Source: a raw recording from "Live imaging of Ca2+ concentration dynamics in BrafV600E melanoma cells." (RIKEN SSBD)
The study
The authors ask what triggers Ca2+ transients in mouse tumour cells, used as a proxy for prostaglandin E2 secretion. The archive holds intravital tumour movies, whole-mouse bioluminescence and recordings of cultured cells.

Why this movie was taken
It is one of a series of 3-min recordings of parental or Tbxa2r-knockout melanoma cells, taken in sequence in six dishes as medium and then thromboxane receptor agonists were added. Here, serum-starved parental cells expressing GCaMP6s receive 500 nM I-BOP, a thromboxane A2 receptor agonist. The moment of addition is not recorded (inferred: around the start). Inferred earlier steps in this dish: medium (33 min before), 10 and 100 nM I-BOP (29, 25 min), 100 nM and 1 µM U46619 (18, 11 min); no washout is recorded. Wide-field, 40x, 0.568 µm per pixel; 19 frames about 10 s apart (4 s exposure), 0 to 180 s. Left: GCaMP6s in grey, brighter when cytosolic Ca2+ rises. Right: same field as dF/F, black (0) through red and yellow to white (1 or more); F is each pixel's 20th percentile over the movie. Field-wide brightness changes were subtracted; movement and focus shifts also appear, and a rise lasting the whole movie does not. Binned and lightly smoothed.

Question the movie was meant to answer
Does cytosolic Ca2+ change in parental cells during the recording with 500 nM I-BOP, and if so in which cells, when and for how long?

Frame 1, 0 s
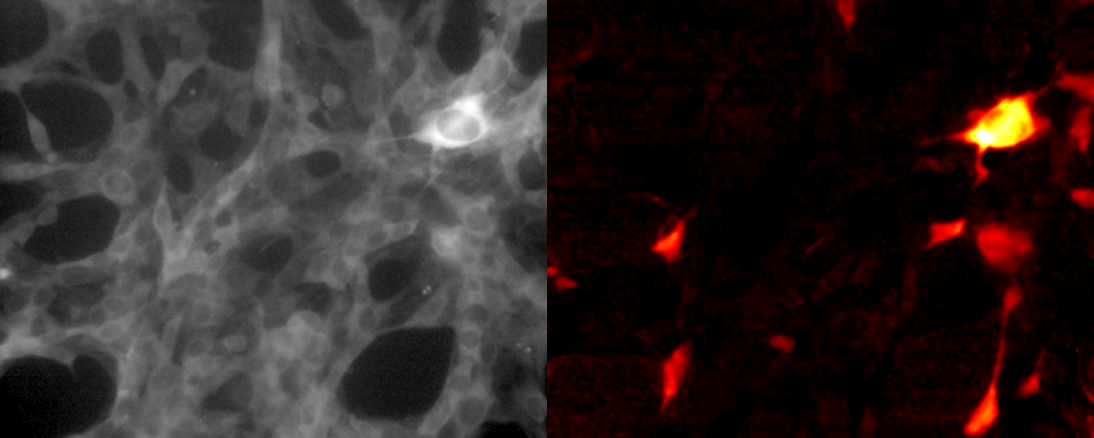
These are cultured BrafV600E melanoma cells, spread and elongated, joined in a crowded network with cell-free gaps. GCaMP6s fills their cytoplasm and brightens when it binds Ca2+. In other cells the thromboxane receptor couples largely through Gq: phospholipase C makes IP3 and the ER releases Ca2+ (PMC13039517); entry across the plasma membrane can prolong the rise, while SERCA and plasma-membrane pumps end it. Raised Ca2+ activates cytosolic phospholipase A2, freeing arachidonic acid for prostaglandin synthesis, and in MDCK epithelium Ca2+ transients trigger PGE2 discharge, though only about one in ten did so (PMC10945702); Ca2+ is therefore a permissive proxy for secretion here. The experiment asks whether 500 nM I-BOP drives this pathway in parental cells. They have probably already met five agonist doses, so their receptors may be partly occupied or desensitised.

At 0 s most cells sit near their own baseline, but a scattered minority do not. One cell has strongly raised Ca2+ through its soma and thin processes, with GCaMP6s bright around a dimmer nucleus. Roughly ten others, including a rounded cell below it and a slender bipolar one, show weaker elevations. Their neighbours stay quiet, so activity is cell by cell rather than a shared wave. The same field was almost silent in its earlier medium recording, so ordinary spontaneous firing explains little of this. With the addition time unrecorded, early I-BOP responses or activity left from the earlier agonist doses are likelier.

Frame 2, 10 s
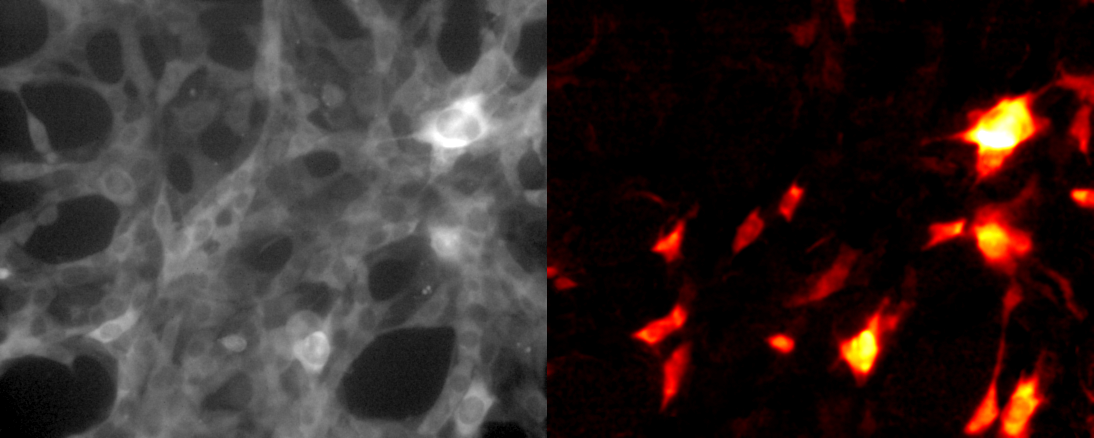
More cells are now raising their Ca2+, each apparently on its own schedule. A cell beside the large lower gap went from baseline to a strong rise within one 10 s interval, and so did a big cell across that gap, which lies against a smaller cell that was already faintly raised at 0 s. The rounded cell intensified, and several elongated cells farther away joined more weakly. The most active cell stayed high, so its elevation outlasts a single frame, while the slender bipolar cell held.

So fast a rise throughout the soma fits regenerative IP3-driven release from the ER, though Ca2+ entry could look the same at this sampling. The recruits are scattered, with quiet cells between them, which argues against one travelling wave; the cell just below the most active one also brightened, so local signalling is possible there. Increasing recruitment would suit I-BOP reaching cells of differing sensitivity, but two frames cannot exclude spontaneous firing.

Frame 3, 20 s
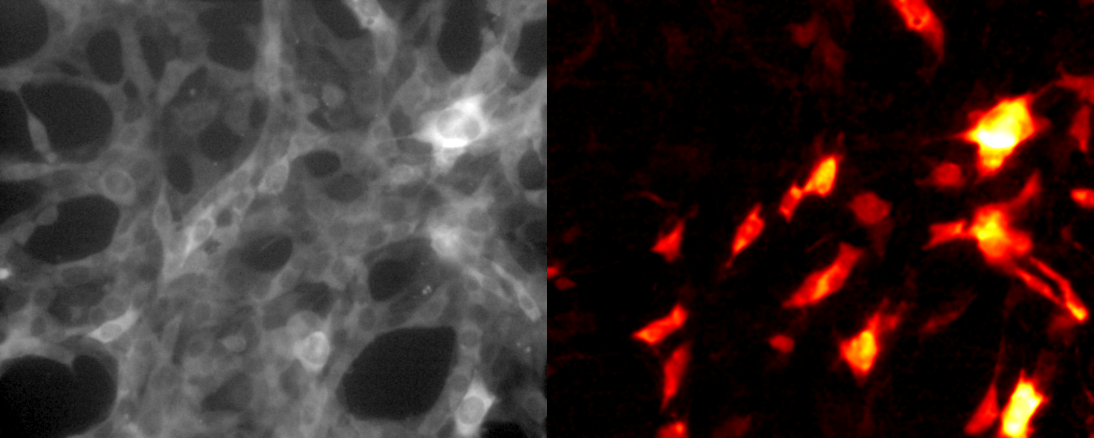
Recruitment reaches its widest extent while the first responders begin to diverge. A cell at the upper edge of the field and one along a diagonal strand of cells go from near baseline to strong Ca2+ elevations within 10 s, and two rounder cells start rising weakly. The cell across the large lower gap climbs further, whereas the one beside that gap, which jumped at 10 s, is already declining. In the bipolar cell nearby the upper swelling has nearly returned to baseline while the tapered lower body is still raised, so some elevations are brief, probably because SERCA and plasma-membrane pumps now outpace release. The most active cell stays high, perhaps sustained by Ca2+ entry, though its display is saturated.

Some recruits touch active cells: the new strand cell adjoins one already raised, and elongated cells beside the central active cluster brighten strongly. Gap junctions or released ATP or prostanoids could link them, but the isolated upper cell and many quiet neighbours still fit independent firing. Two other parental dishes given 500 nM I-BOP are also most active at 20 s, while this field in medium was nearly silent, so this timing is probably set by the agonist addition rather than by chance.

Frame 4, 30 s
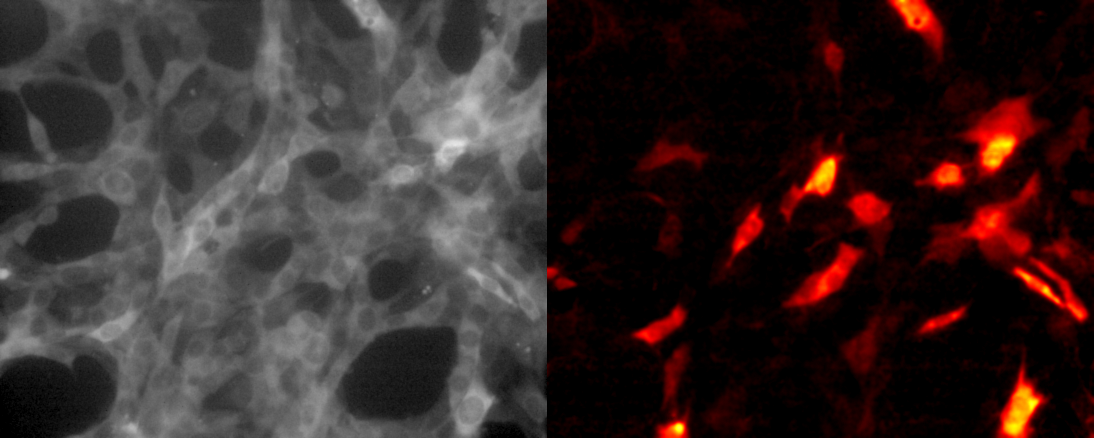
Clearance now overtakes release in several early responders, while others are still rising, so activity is turning over rather than simply spreading. The most active cell, saturated at 20 s, has dropped to a weak elevation, and GCaMP6s in its soma and processes has dimmed with it. Any Ca2+ entry sustaining it was therefore short-lived, and pumps probably dominate now. The central cluster is also falling, and the cell beside the large lower gap is almost back to baseline about 20 s after its jump.

The small cell touching the most active cell's lower edge remains high, so the two are not locked together. Two nearby rounded cells climb more slowly, over at least 10-20 s, and a slender cell and one at the lower edge rise strongly. Of two parallel slender cells, one rises as the other eases. Such staggered timing between neighbours favours cell-autonomous IP3-driven transients, though delayed paracrine signalling remains possible.

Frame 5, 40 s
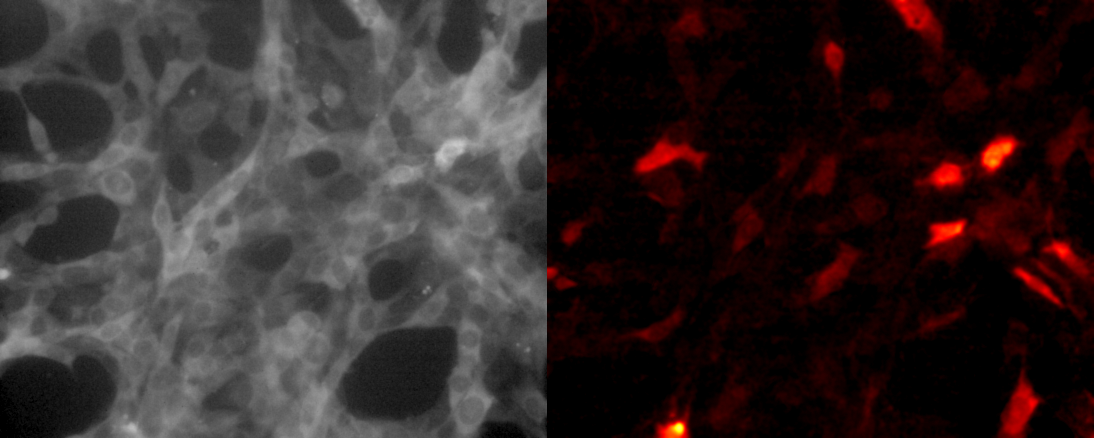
Ca2+ clearance now dominates across the network, and far fewer cells are strongly raised than at 30 s. The diagonal-strand cell fell from a strong elevation to near baseline in one interval, about 20 s after its jump, and the elongated and rounded cells near it faded too. The formerly most active cell and the central cluster are almost quiet. Such fast falls suggest release has stopped, probably by IP3-receptor inactivation or falling IP3, leaving pumps to clear the cytosol.

Activity has not ended. The angular cell beside the fading cluster, raised from 0 to 20 s and mostly cleared at 30 s, rises sharply again, so it can refill its stores and refire within about 20 s; a branched cell far from it strengthens from a weak elevation. The small cell below the first responder, its rounded neighbour and one at the lower edge stay high, with slower clearance or continued entry. The clustering of activity at 10-30 s fits a partly desensitising I-BOP response. A chance burst is unlikely, because parallel parental dishes at this dose peak at the same time and medium gave no such cluster.

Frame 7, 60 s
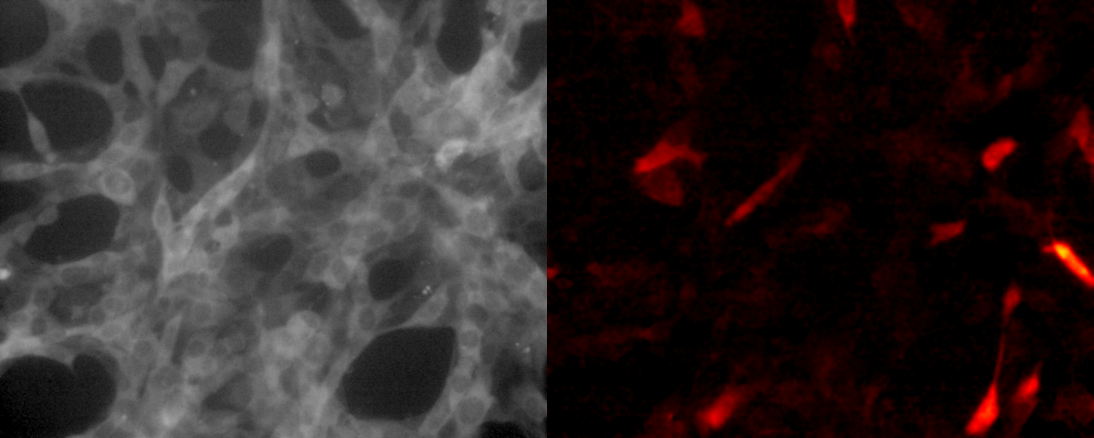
Ca2+ activity now passes partly to new cells and partly back to earlier responders, so the network keeps turning over rather than going silent after the early cluster. The two parallel slender cells have both cleared by 50 s, one about 10 s after the other. A third slender cell beyond them, first weakly raised at 30 s, climbs to a strong elevation held through 50-60 s. These offsets argue against tight coupling, though a slow relay between neighbours is possible. An upper-edge cell peaks at 50 s and is weak again at 60 s. The angular cell peaks at 50 s, then falls steeply.

Kinetics differ between cells: the branched cell and the small cell below the first responder decline slowly, perhaps because Ca2+ entry continues. At the lower right the bipolar thin-process structure, raised at 0-20 s and cleared by 30 s, fires again, its upper swelling first and its tapered lower body 10 s later. This could be Ca2+ spreading through one elongated cell, or two cells firing in succession. A small cell beside the tapered body is also raised again at 50-60 s. Such repeats weaken the idea of a single desensitising response; repeated IP3-driven release under agonist fits better than spontaneous firing, which was rare in this field in medium.

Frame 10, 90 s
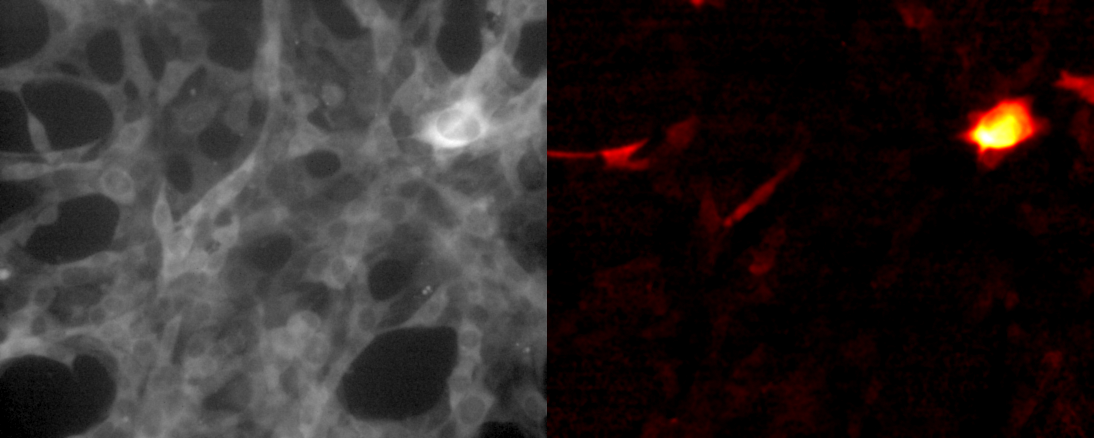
Ca2+ clearance nearly silences the network between 60 and 80 s, then the first responder fires strongly again at 90 s. The brightest slender cell of 60 s loses most of its elevation by 70 s, and the lower-right cells fade by 90 s. In the thin-process pair, the upper swelling clears before the lower, matching their order of rise, but this still fits either one cell or two. One cell at the right edge, raised in the first 20 s, runs against the lull and is raised again at 70-80 s.

The strong event goes from near baseline to display saturation within 10 s, with GCaMP6s bright around the nucleus, and fills the same cell outline as at 0 s. Its ER stores had therefore probably refilled and it remained excitable, so its first fall was not lasting desensitisation. The small cell below stays weak, arguing against tight coupling; a surrounding rim could be out-of-focus light.

Elsewhere, a cell with a long process strengthens from a faint 80 s rise, while a slender cell in the central strand stays weakly raised for at least 30 s. Sparse, asynchronous repeats fit IP3 spiking kept going by agonist, with some spontaneous events possible.

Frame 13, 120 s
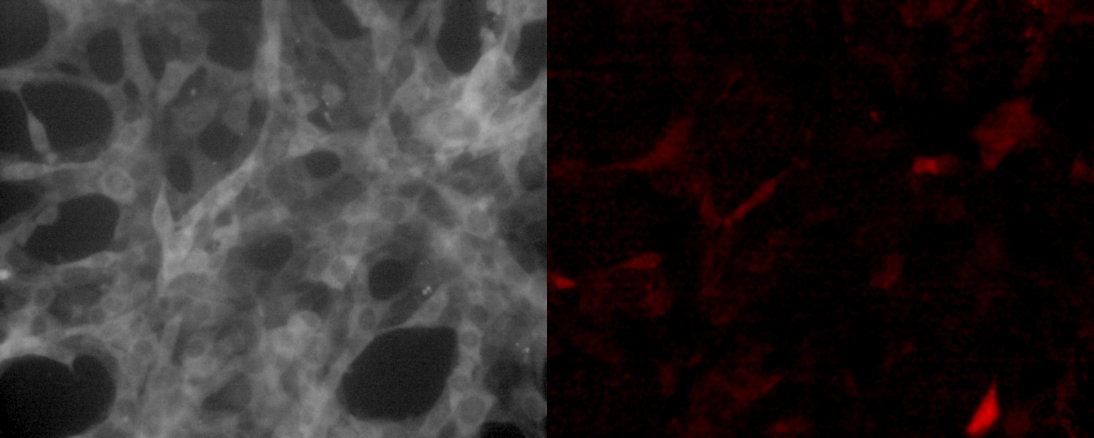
Ca2+ clearance ends the repeat transient in the presumed first responder, leaving the network with mostly weak activity. The cell holds a near-saturated elevation through 100 s, falls partway by 110 s and is weak at 120 s, with GCaMP6s dimming to match. A strong phase of about 20 s, then a steep drop, resembles its first event and fits cycles of ER release, pump clearance and store refilling. Its small neighbour again stays weak.

The thin-process pair also repeats its sequence: the upper swelling rises at 100 s, then the process and lower body at 110 s, and the upper part clears first. This recurrence favours Ca2+ spreading through one elongated cell, probably at several µm/s, though two linked cells remain possible.

The long-process and right-edge cells quieten, the central slender cell stays weakly raised, and two small cells begin rising by 120 s. Repeat firing shows continued excitability, but not whether I-BOP drives it.

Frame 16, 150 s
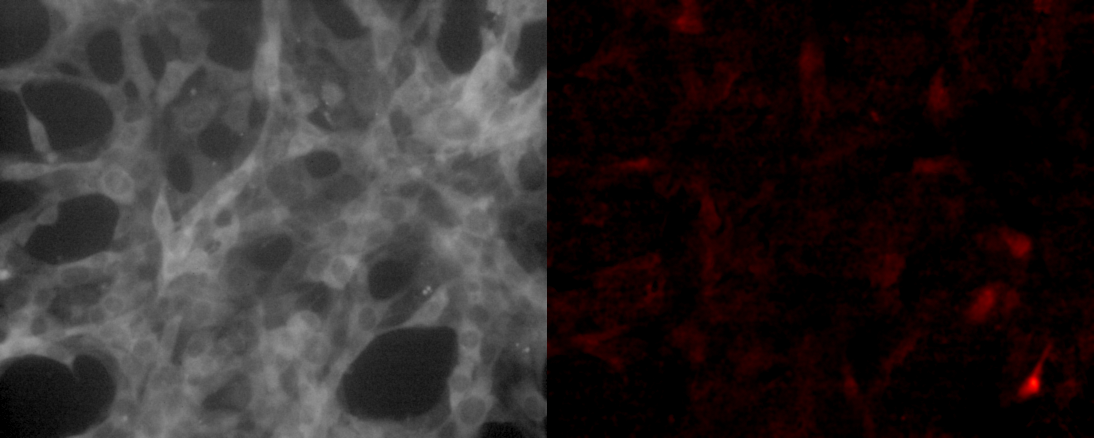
Ca2+ activity stays sparse and keeps changing cells: the first responder returns to near baseline by 130 s, and the tapered cell at the lower edge loses its strong elevation in the same 10 s. The small left-edge cell that was rising at 120 s is also quiet by 130 s, so its transient was brief.

The small neighbour of the tapered cell then jumps from near baseline at 130 s to the strongest rise in the field at 140 s and holds it at 150 s, its soma highest and its thin process also raised. It had fired before, at about 0-20 s and 50-60 s, so this is another repeat. Here it fires after the tapered cell has cleared, whereas at 60 s both were raised together; such shifting phase fits two independent IP3-driven oscillators better than one driving the other. Kinetics still vary: an upper-edge cell peaks by 130 s and is nearly quiet by 150 s, whereas a cell above the new responder climbs slowly over 20 s, perhaps through slower release or Ca2+ entry. Another joins near it at 150 s.

Most neighbours remain quiet, so this is continuing asynchronous firing, probably supported by agonist still in the dish.

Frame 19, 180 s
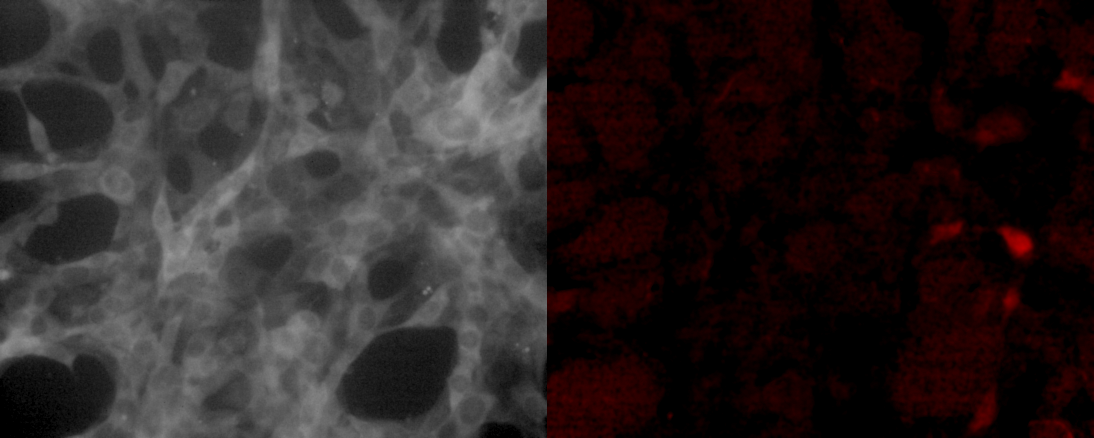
Ca2+ activity remains sparse and asynchronous to the end, largely through repeats in earlier responders. The strong lower-right responder of 150 s is quiet by 160 s, about 20 s after it fired. The angular cell, which fired at 0-20 and 40-50 s, jumps from near baseline at 150 s to a strong rise at 160 s, peaks at 170 s and is weak by 180 s, consistent with brief IP3-driven release and rapid pumping. Its neighbour behaves differently, building from 150 s and staying raised through 180 s, perhaps through continued release or Ca2+ entry.

The lower-edge tapered cell and the small left-edge cell fire again, peaking near 170 s, while an upper-right edge cell also fires and fades. This time the tapered body leads: the upper swelling is quiet at 160-170 s and brightens only at 180 s. That reverses the earlier order, so the pair has no fixed starting end and may be two cells. A faint rise also appears at the first responder's position at 180 s. The faint late haze also fills cell-free gaps, so it is background, not Ca2+.

Parental cells therefore show scattered transients, mostly of 20-30 s and often repeating, without a synchronous response. The near-silent medium recording of this field supports agonist-driven firing; assigning it to the thromboxane receptor still requires knockout cells.

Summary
In these melanoma cells, GCaMP6s reports a balance between Ca2+ delivery to the cytosol and its removal by pumps. The timing fits known IP3-driven ER release followed by SERCA and plasma-membrane clearance, but the movie does not identify the Ca2+ source. At 0 s one cell was strongly raised and about ten were weakly raised. Recruitment of scattered cells peaked at 20 s, when raised cells filled about 9% of the field, and many had cleared by 40 s. Single cells then took turns, often as repeats: the angular cell fired at 0-20, 40-50 and 160-170 s, the first responder again at 90-100 s, and a small lower-right cell at 50-60 and 140-150 s. Most transients lasted 20-30 s at half height; some cells declined more slowly, perhaps through continued entry. No wave crossed the network, and adjoining cells often rose and fell separately. Activity was sparser after the early cluster but never stopped.

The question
Yes, cytosolic Ca2+ changed, in a scattered minority of parental cells at different times, most of them within the first 40 s. The movie answers which cells, when and how long clearly for transient rises, but a sustained rise throughout would be hidden in dF/F. On its own it cannot show that 500 nM I-BOP is the cause. Companion recordings make an agonist effect likely: this field was nearly silent after medium (at most 0.4% of its area raised), a pre-addition recording was similarly quiet, and two other parental dishes at 500 nM also peaked at 20 s, one strongly and one weakly. What remains open is how much is due to this dose, because the field was already active at 100 nM I-BOP and no washout is recorded, and whether the thromboxane receptor carries the effect, which needs the knockout cells and a vehicle control.

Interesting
1. The same cells answer twice. About 80% of the area raised in this field at 100 nM I-BOP was raised again at 500 nM, against about 10% expected by chance, and among 11 shared sites the order of onset was similar (rank correlation 0.8). Sensitivity and delay are therefore probably lasting properties of each cell, such as receptor number or store content. High confidence in the repetition, low in its cause. Test by receptor staining after imaging and single-cell uncaging of IP3.

2. Some cells oscillate. The tapered lower body was raised at 0-20, 60-70, 110-120 and 170 s, suggesting a period of 50-60 s; the first responder's two strong events were about 90 s apart. The upper swelling led the tapered body at 50-60 and 100-110 s but followed it at 170-180 s, so a fixed initiation site is unlikely and two cells are possible. Moderate confidence in repetition, low in the periods. Test with longer, faster imaging, a membrane label, and IP3-receptor or Ca2+-entry blockers.

3. The early cluster fades to sparse firing. Partial desensitisation is plausible: in HEK cells the human TP-alpha receptor was almost completely desensitised to a second U46619 dose 15 min later, after washout (PMC2680961), yet these cells still respond after several doses and without recorded washout. Liquid addition alone is unlikely, since medium gave no cluster, but released ATP or prostanoids could contribute. High confidence in the decline, low in its cause. Test with timed vehicle additions, apyrase, a thromboxane receptor antagonist and knockout cells.

